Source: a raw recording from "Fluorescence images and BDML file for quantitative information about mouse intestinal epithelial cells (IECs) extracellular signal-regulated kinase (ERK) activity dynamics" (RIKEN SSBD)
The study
ERK activity was imaged in mouse small-intestinal epithelium, in a living mouse and in organoids. Organoid experiments have a 5-frame baseline and a 30-frame run after TPA, EGF or a kinase inhibitor. Only part of the set is available.

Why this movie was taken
As the reference run before an EGFR inhibitor. This is inferred: the archive lists the file as both "before treatment" and "treated", but it has the 5-frame pre-drug format. The organoid is in Matrigel with EGF/Noggin/R-spondin medium and expresses EKAREV-NLS, a nuclear FRET sensor, imaged by two-photon at 840 nm. Left, grey: sensor brightness (CFP+FRET), showing nuclei. Right: FRET/CFP ratio, blue (0.83, lower ERK activity) to red (1.36, higher), dimmed by brightness; the range is for this movie only. Top: maximum projection of 26 planes 4 µm apart (ratio from the brightest plane, so depths mix). Bottom: plane 13 alone. 0.497 µm/pixel; 5 frames, 60 s apart, 0 to 4 min. Background subtracted, lightly smoothed; drift not corrected. Channel order is inferred. Colour outside nuclei (debris, autofluorescence) does not report ERK.

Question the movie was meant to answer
What is the ERK sensor ratio in individual nuclei before inhibitor, does it differ between cells, and does it change over four minutes?

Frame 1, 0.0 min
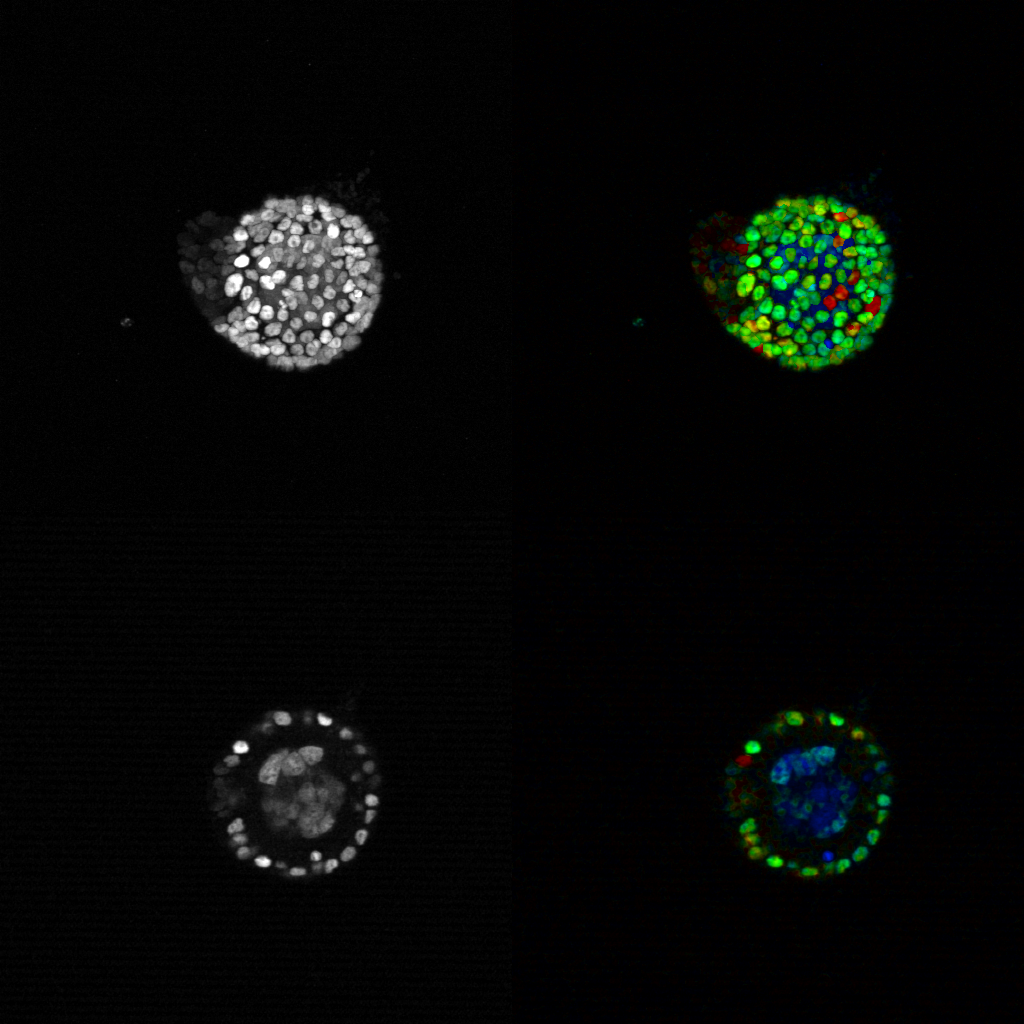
The organoid is a closed shell of mouse intestinal epithelium, with the single plane showing one ring of nuclei around a lumen. The cells' basal sides face the Matrigel and their apical sides face the lumen. EGF in the medium, plus ligands the cells make themselves, can activate EGFR and drive Ras–Raf–MEK–ERK signalling, which supports proliferation and survival. In each nucleus, ERK phosphorylates EKAREV-NLS and opposing phosphatases reverse this, so the FRET/CFP ratio reports their balance. Other work on mouse intestinal epithelium attributes sustained ERK activity mainly to ErbB2 and pulses to EGFR, and EGFR inhibition stops ERK waves in human colon organoid monolayers (PMC9499537). An EGFR inhibitor, probably the next step, would therefore be expected to remove pulses more than the shared baseline.

Before inhibitor, ERK activity is uneven: most wall nuclei have mid-range ratios, while scattered single nuclei and a few small groups, about one in ten, are much higher, sometimes beside mid-range neighbours. One frame cannot tell pulses from stable differences. A small wall nucleus has a very low ratio, perhaps because the cell is dying. The dim nuclei bulging from one side, possibly a bud, range from low to very high and are less reliable because sensor signal is weak. The lumen holds low-ratio nucleus-like bodies and diffuse material, probably shed cells and debris, which should not be counted as epithelial ERK activity.

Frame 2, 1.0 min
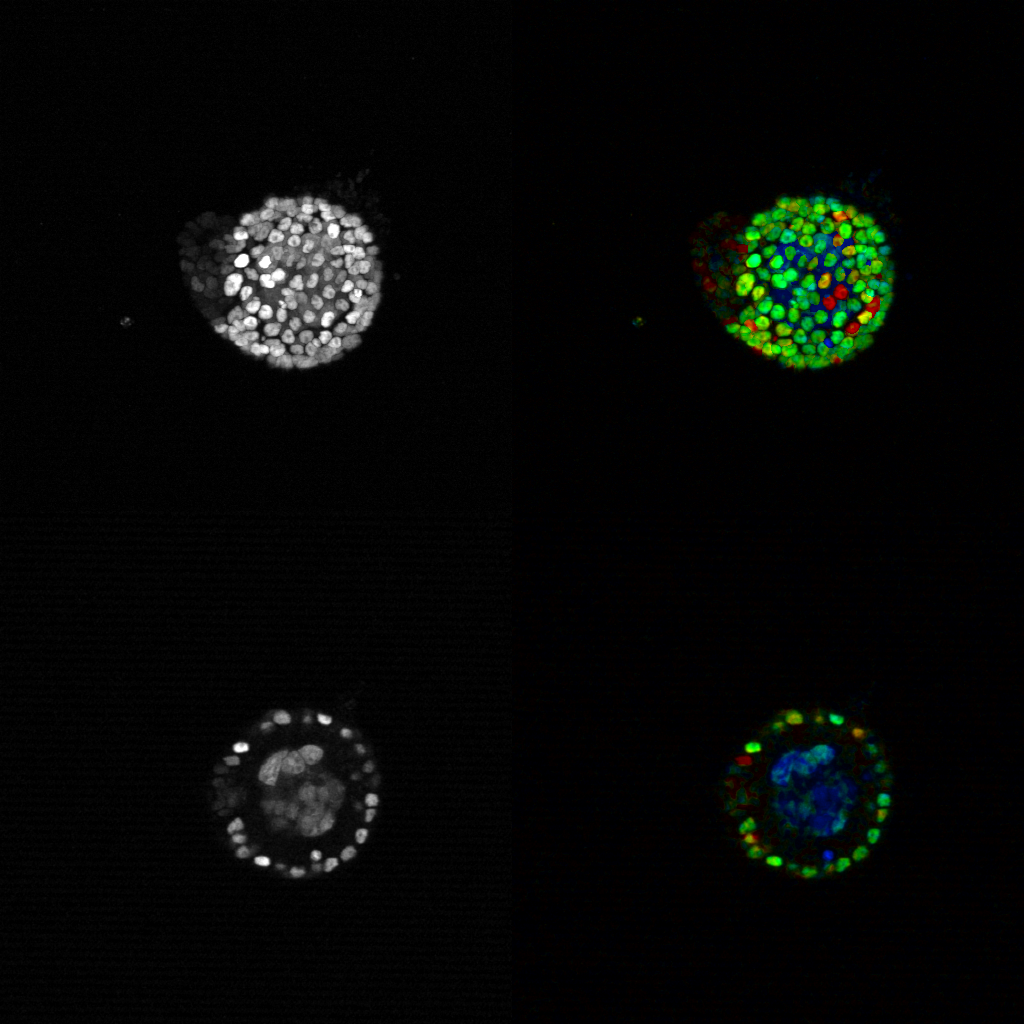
The pattern of ERK activity mostly persists over this minute, while several cells shift on their own. A neighbouring pair of high-ratio nuclei on the near face stays high, as does a high nucleus in the sectioned wall, so these cells were not caught in a flash shorter than a minute. Close to the pair, one mid-range nucleus moves up and another high one falls. Farther toward the edge, a partly high nucleus becomes uniformly high. Two mid-range nuclei touching a strongly high one begin to rise, one on each side of it, and a dimmer nucleus at the rim jumps from mid-range to high.

These opposite changes, several of them well beyond the typical frame-to-frame scatter, suggest that ERK phosphorylation and dephosphorylation are balanced cell by cell, perhaps through local ligand release, rather than by a shared change in the medium. One interval cannot show whether they are pulses, and the dim bulge is too weak to judge.

The small low-ratio nucleus stays low and lies slightly to the luminal side of the ring, which fits a dying or extruding cell, though no movement is seen.

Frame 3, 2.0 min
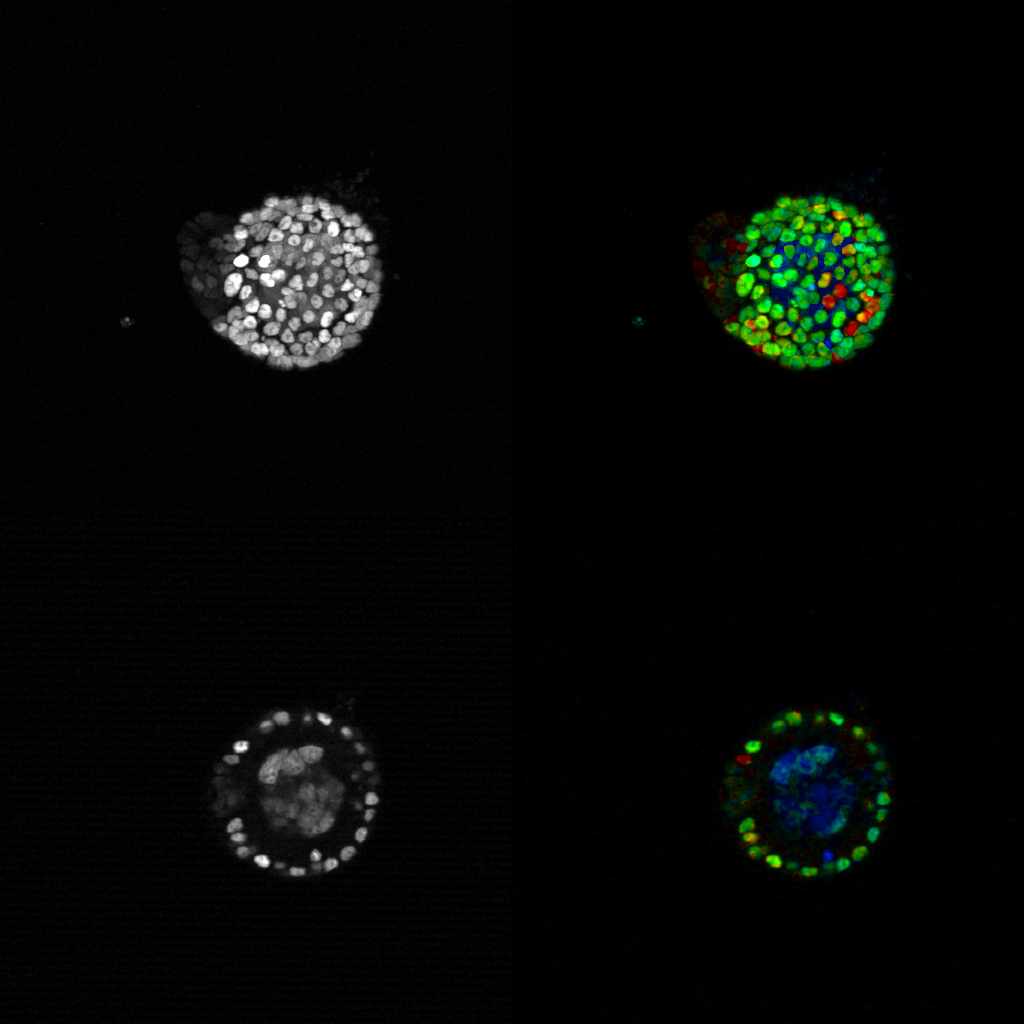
ERK activity is still adjusted cell by cell, with the clearest changes in a small cluster near the organoid's edge. There, an intermediate-ratio nucleus between two high ones rises, the high nucleus on one side begins to ease down, and the one on the other side stays high. A smaller neighbour on the far side of the easing nucleus also climbs from just above mid-range to high. Both rising cells touch the one that was high first, the order expected if that cell had released ligand to its neighbours, as in other epithelia where EGFR ligands pass ERK activity between cells (PMC8548211). Three frames and so few cells cannot exclude coincidence, and nothing here reports ligand.

The near-face pair remains high for a third frame, so this activity lasts at least two minutes. In the single plane, one upper-wall nucleus drops toward mid-range while the high nucleus across the ring holds. Phosphatases may be outpacing ERK there, but several upper-wall nuclei are brightening steadily as they shift into focus, which makes that drop uncertain.

Most nuclei stay mid-range, so there is no organoid-wide trend. The small luminal-side nucleus remains low and in place, giving no evidence yet of extrusion.

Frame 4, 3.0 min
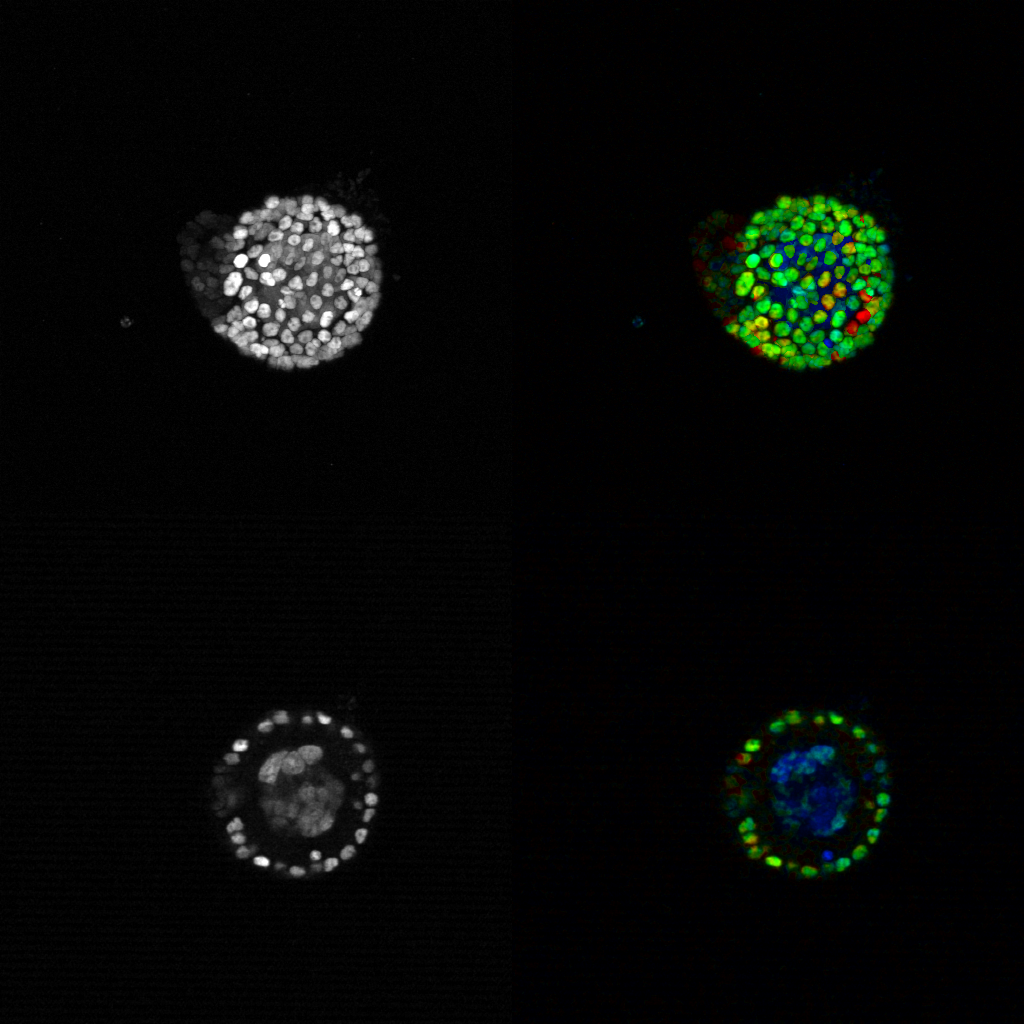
ERK activity is now falling in the near-face pair of cells that had stayed high from the start. Both nuclei drop together to an upper-mid ratio, so dephosphorylation has probably overtaken ERK in each. This fits the end of a pulse lasting at least two minutes better than a permanently high state, though the pulse's start was missed. Their parallel fall could reflect shared loss of local ligand or similar feedback timing. As they fall, a mid-range neighbour next to the pair starts to rise.

In the edge cluster, the middle nucleus continues up to a strongly high ratio and the nucleus that was high first continues down to upper-mid. That cell's smaller neighbour holds at the high level it reached a minute ago, and the high nucleus on the other side stays high. Changes in the same direction over two or more intervals make noise less likely. Activity may be passing from the first-high cell to its neighbours, but the cell on the other side was already high, so it is not a simple wave.

In the sectioned wall, the persistently high nucleus also weakens. Its brightness is steady and the projection shows the same fall, so loss of focus is an unlikely cause. Most nuclei remain mid-range, and the low luminal-side nucleus stays put.

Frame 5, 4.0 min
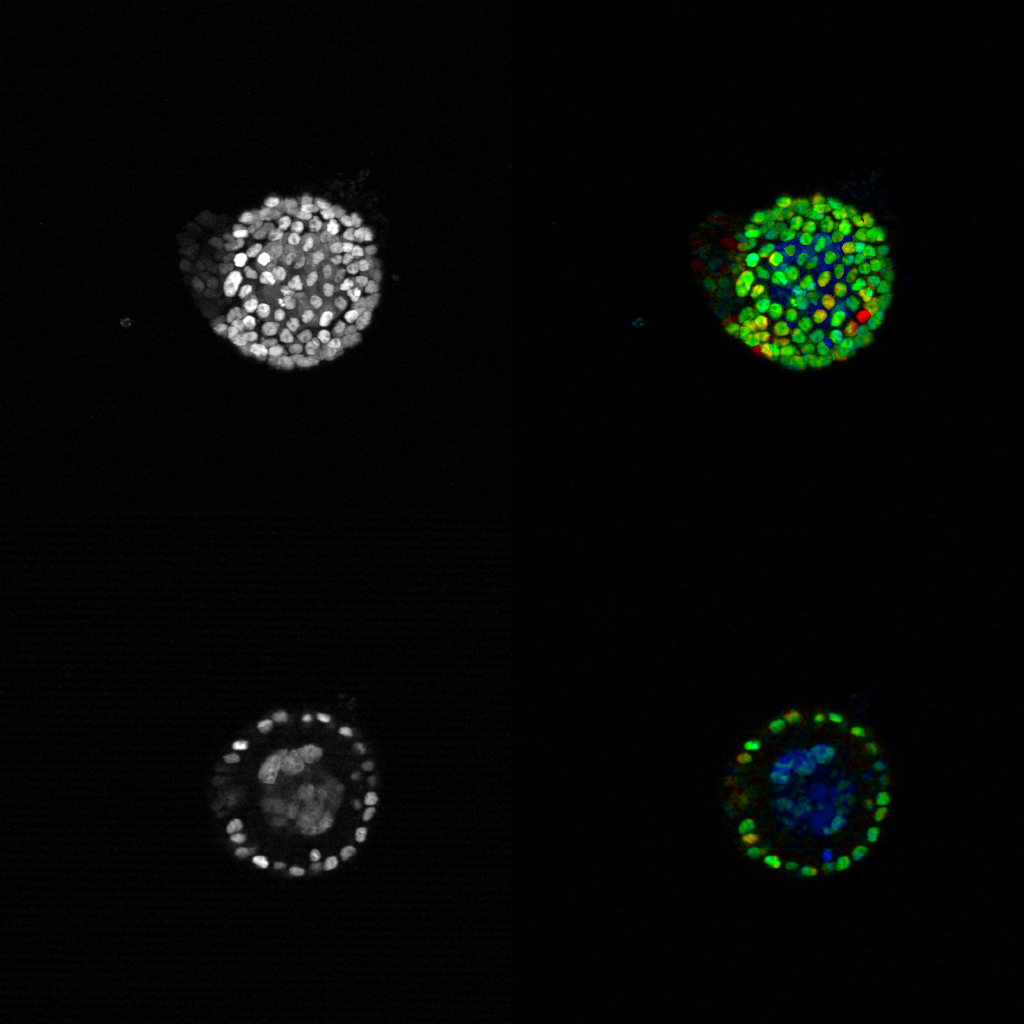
The high-ERK state has narrowed sharply on the near face, to two touching nuclei in the edge cluster, as their neighbours wind down. There, one nucleus stays strongly high while an adjoining high one eases down. The smaller nucleus nearby, which began mid-range and was high at 2 and 3 min, drops back to upper-mid, so most of a pulse, rise and fall, fits within the run. The dimmer rim nucleus that rose at 1 min also returns toward mid-range. Activity this close together is therefore not kept in step, so if shared ligand links these cells, each probably adds its own receptor level or feedback timing. Of the near-face pair, one member declines further while the other holds at upper-mid, and the neighbour that began to rise a minute ago is now as high as they are. This looks like staggered activity in adjoining cells rather than one shared decay.

At the base of the bulge, the wall nucleus that had been high keeps falling, and small rises nearby are within noise. Most nuclei stay mid-range, and the low luminal-side nucleus has not moved.

The baseline is thus uneven but roughly steady overall, with individual cells shifting over minutes. Because some cells fall without any drug, inhibitor effects should be judged across many nuclei. Four minutes is too short to measure pulse frequency.

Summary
In this organoid, EGFR-family signalling can drive Ras–Raf–MEK–ERK while phosphatases and feedback oppose it, and EKAREV-NLS reports the balance in each nucleus. From 0 to 4 min most epithelial nuclei kept mid-range ratios (median about 1.1 throughout), with a scattered minority higher. A near-face pair stayed high from 0 to 2 min and fell together at 3 min; one fell further at 4 min while the other held and a neighbour rose. In the edge cluster, one nucleus climbed from mid-range to strongly high between 0 and 3 min and remained high at 4 min, while adjoining high nuclei eased at different times. A smaller neighbour and a dimmer rim nucleus each rose and then fell within the run. Several other near-face nuclei that began high, away from this cluster, declined from the start. In the sectioned wall, one high nucleus held until 2 min and then weakened; another dropped at 2 min, but a focus shift makes that one doubtful. Strongly high nuclei went from about 8–10 of 82 measured at 0 to 2 min to 2 at 4 min, although the mid-range majority barely moved. The epithelium thus holds a fairly steady common level while individual cells shift over minutes, probably through pulses, most of them only partly captured. A small luminal-side nucleus stayed low throughout.

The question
Partly answered. Most wall nuclei sit mid-scale, and every frame shows clear differences between cells, supported by the single plane, where depths do not mix. Some nuclei change within four minutes: the near-face pair falls (2 to 4 min), an edge nucleus rises (0 to 3 min), its small neighbour rises and falls (0 to 4 min) and a wall nucleus weakens (2 to 4 min). These changes are several times the typical frame-to-frame scatter, go in opposite directions and occur with steady sensor brightness, which argues against bleaching or a change in the medium; focus and ratio noise could explain smaller shifts. The brightest ratios exceed the display scale, so their peaks are unknown. Five frames cannot give pulse frequency. This run does not test EGFR dependence, but in a CHIR99021-treated organoid of the same set, most high nuclei disappeared over about ten minutes after EGFR inhibitor while a lower mid-range level remained, as expected if EGFR drives pulses more than the baseline.

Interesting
1. In the edge cluster, two nuclei rise beside one that was high first and is falling, and a neighbour of the near-face pair rises as the pair falls. Cells may pass activity on by shed ligand and respond with different feedback timing. Confidence is low: shuffling ratios among nuclei gives only weak support for clustering, and depths mix in the projection. Longer tracking with neighbour-shuffled controls, with and without an ADAM17 inhibitor, would test this.

2. The small luminal-side nucleus stays very low. It may be dying, or be a distinct cell type with little ERK activity. The low ratio is certain; its cause is not. Mitosis seems less likely, since CDK1 can also phosphorylate EKAREV-type sensors (PMC7615346) and would probably raise the ratio. Dying cells start ERK waves in human colon monolayers (PMC9499537), but no ring of activity surrounds this one. Longer imaging with a caspase reporter, then lineage staining, would distinguish these, and a non-phosphorylatable sensor would show whether the low ratio is ERK-dependent.

3. The bulge nuclei are dim and mixed, yet include persistently high ratios. This could be a bud with stronger ERK activity in some cells and weaker sensor expression, since the sensor is gradually silenced in mouse intestinal epithelium (PMC6387119), but background error in weak signal is as likely. Phospho-ERK with Lgr5 or lysozyme staining, plus the mutant sensor, would decide.

